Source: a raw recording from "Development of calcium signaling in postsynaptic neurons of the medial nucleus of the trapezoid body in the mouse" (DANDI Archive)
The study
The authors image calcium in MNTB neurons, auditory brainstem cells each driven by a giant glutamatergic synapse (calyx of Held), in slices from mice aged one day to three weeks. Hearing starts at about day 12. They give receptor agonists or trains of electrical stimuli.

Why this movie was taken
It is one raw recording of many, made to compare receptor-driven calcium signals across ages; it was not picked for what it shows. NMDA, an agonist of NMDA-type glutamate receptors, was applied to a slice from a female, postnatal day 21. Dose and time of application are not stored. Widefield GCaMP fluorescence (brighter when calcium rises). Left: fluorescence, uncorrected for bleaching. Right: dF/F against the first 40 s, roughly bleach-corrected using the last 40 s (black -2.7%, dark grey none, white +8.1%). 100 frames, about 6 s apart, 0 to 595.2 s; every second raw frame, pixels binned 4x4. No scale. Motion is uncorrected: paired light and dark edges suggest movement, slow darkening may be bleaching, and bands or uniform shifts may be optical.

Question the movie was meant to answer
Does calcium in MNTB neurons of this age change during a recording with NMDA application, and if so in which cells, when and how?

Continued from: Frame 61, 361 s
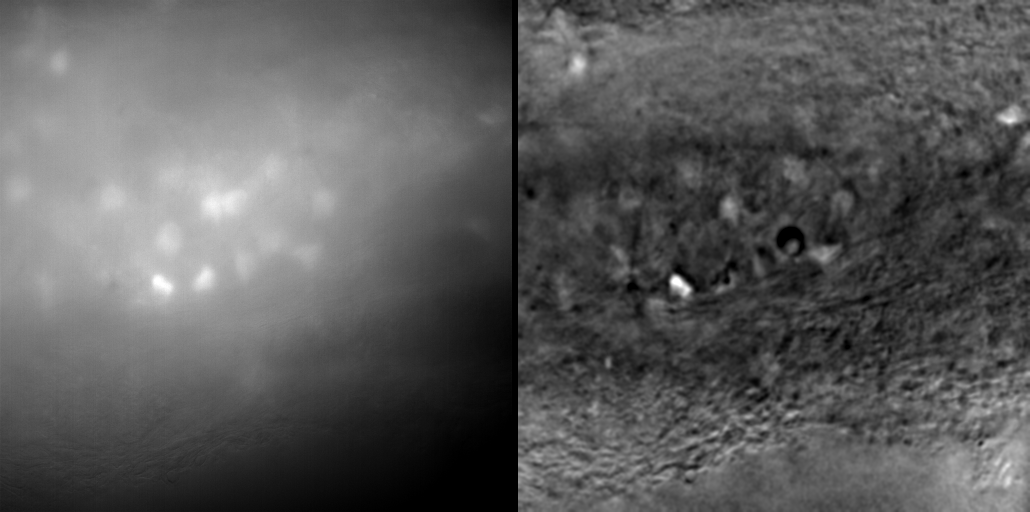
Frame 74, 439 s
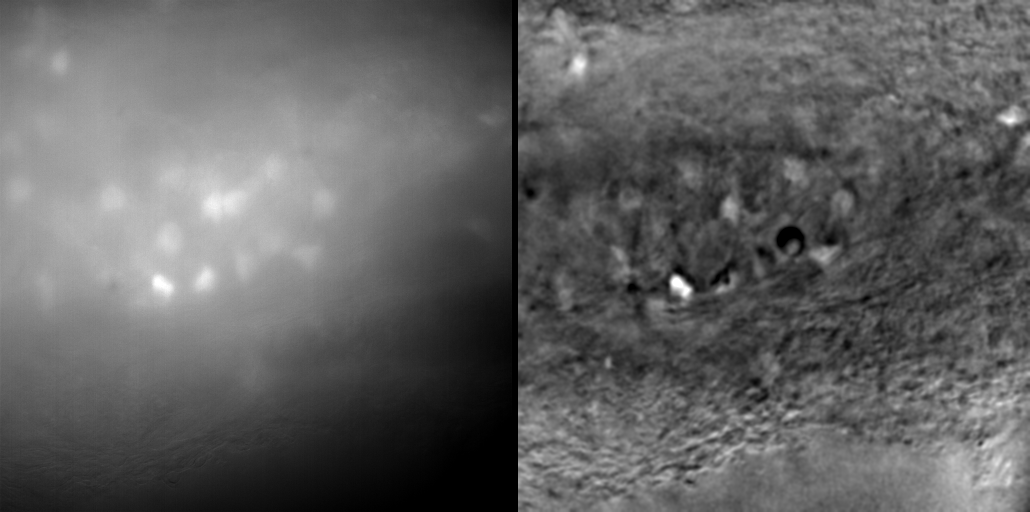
The neurons are close to a plateau for another 78 s: no new soma joins, and none clearly recovers. The rounded central soma and the two outlying upper spots keep their places and contrast, while the swings in overall brightness cross cells and neuropil alike and are optical. If calcium underlies these signals, slow entry must be matched by pumps and exchangers. A persistent response to NMDA could look like this, but so would cells that have settled at a new depth.

The wedge beside the ring-shaped neuron loses a little ground as a candidate for calcium entry, because its dark cap becomes slightly deeper and more compact by 415 s and stays so while the wedge barely changes. The tissue is still sliding slowly in the direction of the earlier jolt, which can deepen such a cap without any calcium change.

The ring-shaped neuron's crescent shows no recovery, and its depth in dF/F is hidden by the display's black limit. The lower soma's core likewise touches the white limit, but its raw fluorescence shows only a small further gain, to about 6.9% above its surroundings, flattening after about 400 s.

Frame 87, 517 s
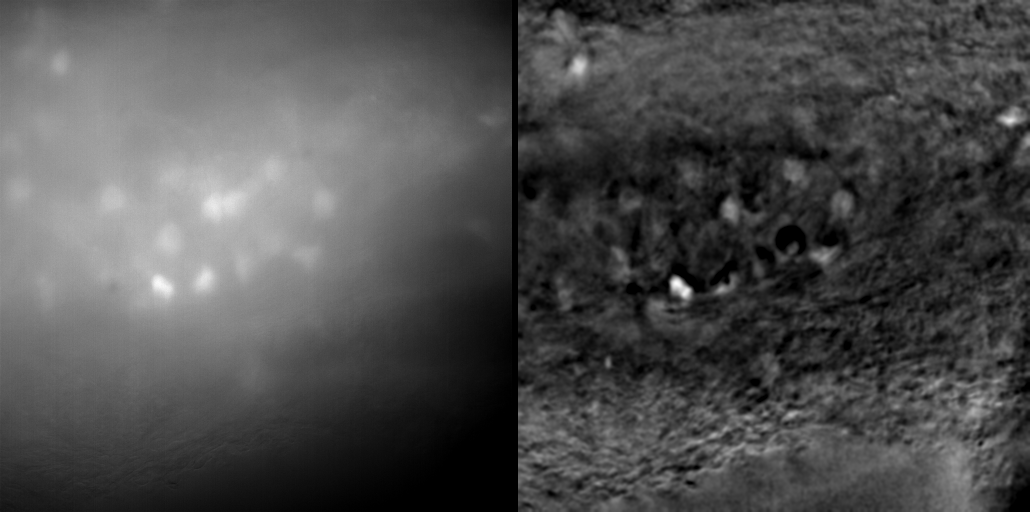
The neurons still show no shared NMDA response, and none clearly recovers. The rounded central soma and the two outlying upper spots stand out from nearby tissue as before, so any raised calcium there is still being held by slow entry matched to extrusion. The fall in dF/F by 517 s crosses cells and neuropil and is optical. It also makes the lower soma's two lobes visible again, which is not evidence that calcium is being cleared.

The dark cap above the wedge beside the ring-shaped neuron looks deeper and wider by 493 s, but most of that comes from the general darkening. Relative to its surroundings the cap loses only about another 0.2%, which continued slow sliding can explain.

A more interesting change may be starting at the very end: from about 511 s the lower soma's neighbour begins to brighten slightly relative to its surroundings, even when its movement is allowed for. It is barely beyond noise so far. The ring-shaped neuron's crescent persists, with any deepening hidden by the black limit.

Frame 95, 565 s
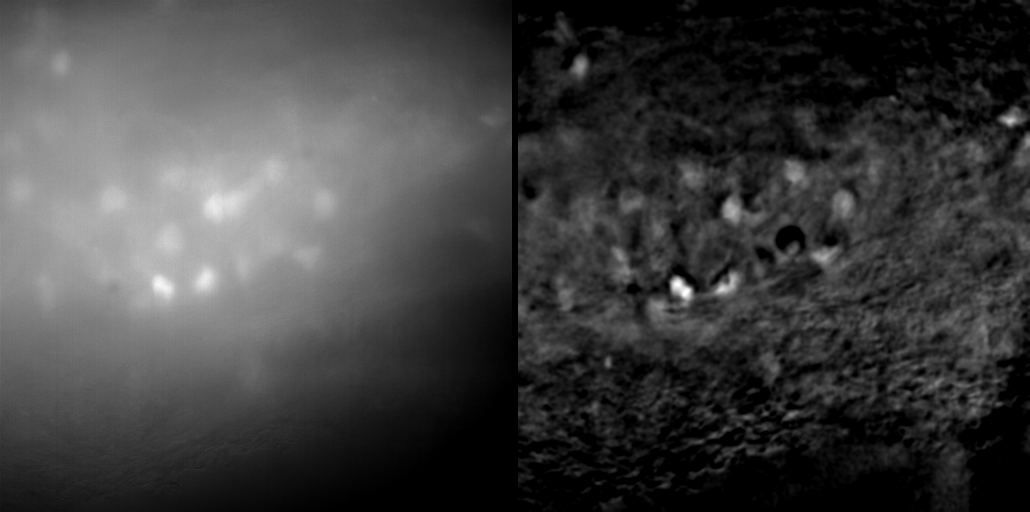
One neuron now brightens on its own: the neighbour of the bright lower soma, which I had attributed mainly to movement or swelling because only its outline was lit. The rise begins at about 511 s, and by 565 s the whole soma's contrast with its surroundings has grown from about 8.4 to 9.9%. The lower crescent thickens, the dark area inside its upper edge narrows, and the gain remains when the cell is followed as it moves. Sideways drift should brighten one edge at the other's expense, and refocusing should concentrate light toward the middle, whereas here the body and its surrounding halo brighten together. That favours calcium slowly accumulating through NMDA receptors or depolarization-opened channels, although a depth change particular to this cell is not excluded. The growth is visible by 559 s, before the margins collapse at 565 s, so that optical swing did not create it.

The lower soma eases slightly over the same period, losing under a tenth of its gain. The central soma and the two outlying upper spots persist, the ring-shaped neuron's crescent does not recover, and the dark cap beside it no longer deepens. A single cell changing this late, without its neighbours, is not a shared NMDA response.

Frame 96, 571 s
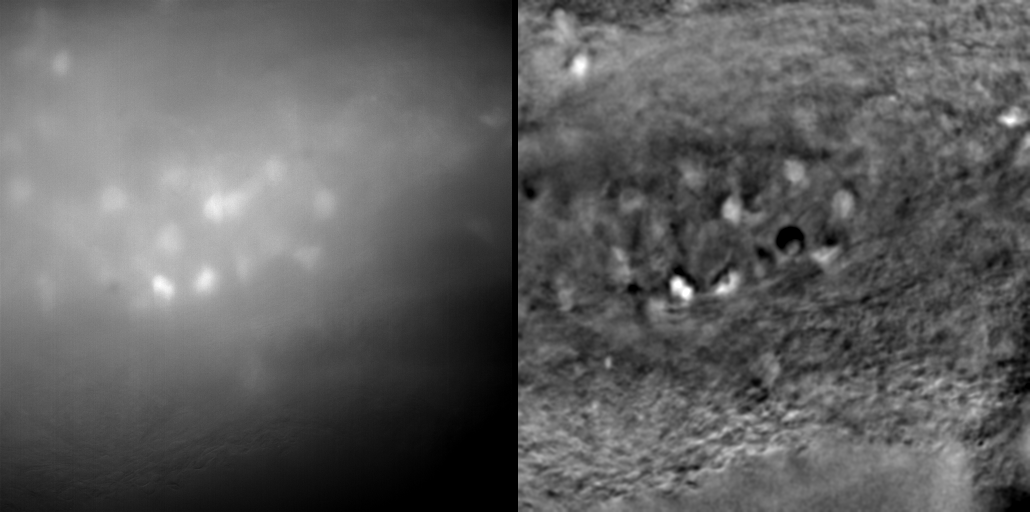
The neurons show no new calcium response over these 6 s. In the bright soma's neighbour any further rise is too small to tell from noise in one step; its lower crescent and dark upper flank keep their shape. If calcium has been accumulating there since about 511 s, entry still at least matches extrusion.

The lower soma's two lobes, the central soma and the outlying upper spots also persist, while the ring-shaped neuron's crescent does not recover. The margins' rebound from dark to bright crosses neuropil and fibrous tissue and is optical. The cellular patterns outlast it.

The lower pair and the ring-shaped neuron all have losses on their upper sides, which suits the shared displacement seen since about 345 s. That displacement explains the dark flanks but not the neighbour's late gain, which is larger than the small movement of this period could produce. These frames also fall within the window used for bleach correction, so a slow, tissue-wide rise lasting to the end could be partly removed.

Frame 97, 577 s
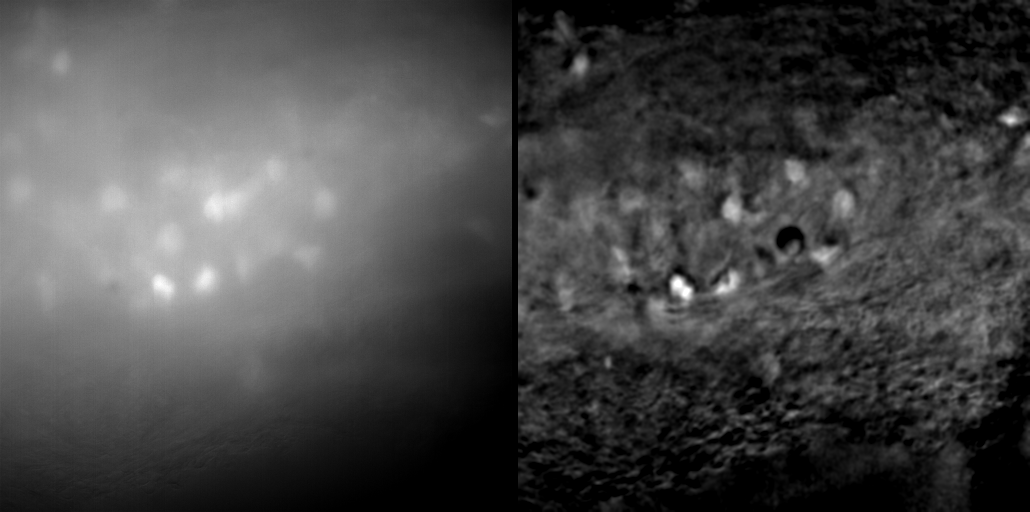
The neurons show no new calcium response or recovery over these 6 s. The lower soma's two lobes, its neighbour's lower crescent and the rounded central soma keep their shape. Any raised calcium there is still being held, with NMDA-driven or depolarization-driven entry matched by pumps and exchangers, but cells settled in a shifted position would look the same.

The upper-left outlying soma dims, but so does the tissue around it as the margins collapse from bright to dark, so this is optical and not calcium being cleared. The dark cap beside the ring-shaped neuron looks slightly shallower, yet nearby neuropil lightens too, so that cell has not clearly regained calcium or indicator. The ring-shaped neuron's crescent stays as dark as before, pinned at the display's black limit, so a small recovery could be hidden.

The neighbour's crescent has now held through two opposite background swings. Its late change therefore belongs to that cell, though this does not separate calcium from refocusing.

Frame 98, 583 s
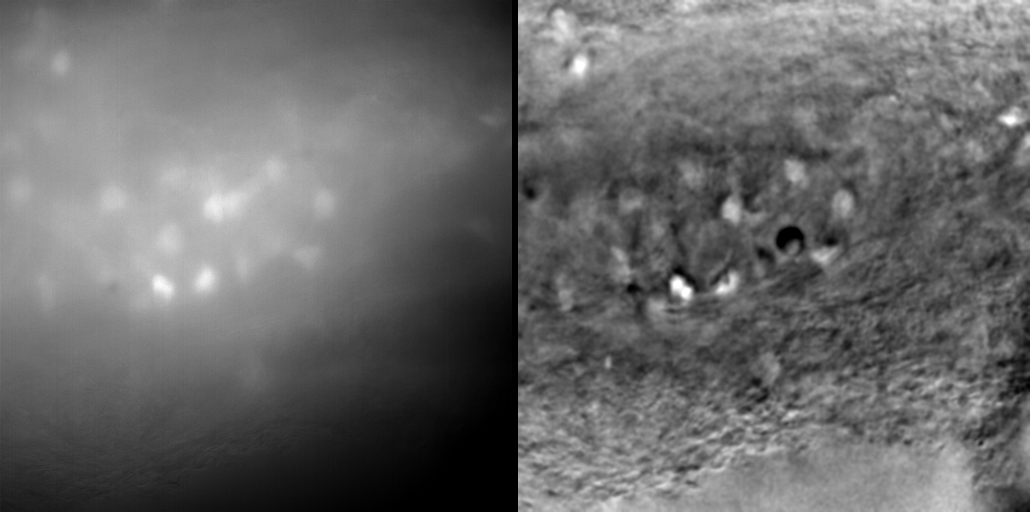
The neurons show no new calcium response or recovery over these 6 s. The lower soma's two lobes, its neighbour's crescent and the rounded central soma keep their shape and dark upper flanks. If calcium is raised in them, extrusion is still keeping pace with entry and not clearing it; settled displacement remains equally consistent with this.

The upper-left outlying soma brightens again, but together with its surroundings as the margins rebound. Its dimming at 577 s therefore reversed with the background, which supports the optical reading over a brief fall and return of calcium. The rebound is also strong in the smooth, dim lower margin, where no somata are resolved, so it cannot be taken as a neuronal NMDA response.

The dark cap beside the ring-shaped neuron is as deep as before, so the slight shallowing at 577 s was not the start of recovery. The ring-shaped neuron's crescent persists too, with its depth still hidden by the black limit.

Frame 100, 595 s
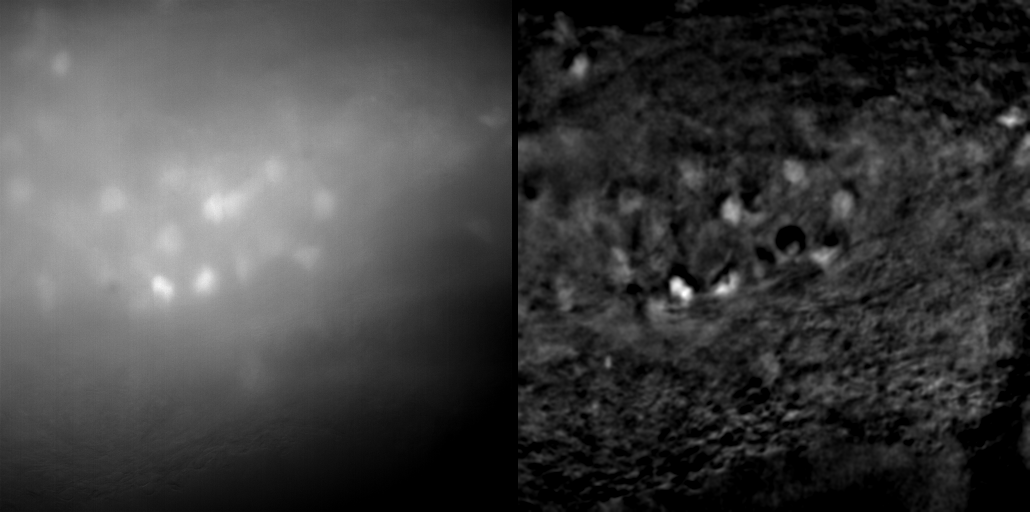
The neurons end the recording with no shared NMDA response and no clear recovery. The deep fall in dF/F at 595 s takes neuropil, fibrous tissue and the smooth lower margin down together, so it is optical and not calcium being cleared. The lower soma's two lobes, the central soma and the two outlying upper spots outlast it, as does the ring-shaped neuron's crescent. The lower soma's neighbour levels off after its late rise.

My focus on the brightest cells passed over several hazy, rounded somata above and beside the ring-shaped neuron. They have gained slowly for most of the recording and end about 2-3% above their surroundings, most without an obvious dark partner. Small, sustained calcium loads could explain this, but these cells have also become sharper while the ring-shaped neuron has blurred away. Coming into focus would narrow their light as it brightens, which is what has happened, so a depth change explains them better.

At most, then, a few neurons gained calcium, and the neighbour's late, whole-cell rise is the case that focus and displacement explain least well. Limited NMDA receptor entry at P21 would fit, but the unknown application time leaves it unproven. The recording cannot show that receptors are absent.

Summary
MNTB principal neurons relay spikes from calyces of Held. NMDA receptors can admit calcium when a co-agonist is bound and depolarization relieves magnesium block; pumps and exchangers remove it. In other work, magnesium blocks the postsynaptic receptors at rest, and after hearing onset they are mainly GluN2A/2C types (PMC5541344), so a small response at P21 would be unsurprising but receptors should still be present.

Through 48 s no soma shows a convincing rise, but one ring-shaped neuron progressively loses rim fluorescence. From about 60 s a lower soma brightens, with smaller rises in central, wedge-shaped and outlying upper somata by 102 s. These climbs steepen together from about 156 s, continue without a plateau to about 310 s (the lower soma to about 400 s), then hold. A sideways jolt at about 337-355 s creates many dark flanks. The lower soma's neighbour brightens late, from about 511 s. None clearly recovers by 595 s, although the lower soma eases slightly.

The ring-shaped neuron loses about two thirds of its sharpness while most brightening somata gain sharpness. That exchange points to a change in focal depth.

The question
The movie answers this only partly. Fluorescence changes in individual somata, but calcium change is not proven. There is no abrupt or reversible shared response: 0 and 48 s show no convincing somatic rise, 210 s shows scattered climbs in progress, and 517 and 595 s show them sustained. Most slow risers, including the lower soma, the central soma and the outlying upper somata, brighten and narrow together as cells coming into focus would, so they are weak evidence for calcium. The best single candidate is the lower soma's neighbour, whose whole body brightens after 511 s beyond what movement or sharpening explains. The best hint of a common event is the steepening near 156 s, but tissue movement starts with it. In two companion NMDA recordings from other animals, aged P14 and P21, about a third of somata jump together at 150-180 s; here only one outlying soma makes a comparable jump. That timing is suggestive only, because application time is not stored, and a small or tissue-wide rise could be hidden by bleach correction and optical swings.

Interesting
1. The ring-shaped neuron loses its rim from about 30 s, becomes a filled disc by 102 s and later fades into haze. Defocus is likeliest; indicator entering the nucleus, as reported for injured, calcium-loaded neurons in slices (PMC11232372), then leaking out, is possible. I am sure of the loss, not its cause. Z-stacks with a calcium-insensitive fluorophore and a membrane-integrity dye would separate these.

2. Somata brighten at different times, with the lower pair about seven minutes apart. The late one is the harder to explain by focus. Uneven receptor expression, magnesium block or agonist access could contribute, with low confidence. Focus-locked imaging with timed NMDA, an NMDA antagonist, and low magnesium with glycine, ending with ionomycin, would test it.

3. The tissue moves by about a tenth of a soma's width in all, with upper and lower parts sliding in different directions. That is certain, but it looks more like sliding or shear than outward expansion, so swelling from NMDA-driven ion and water entry stays a guess. Volume imaging with vehicle controls and reduced extracellular chloride would test it.

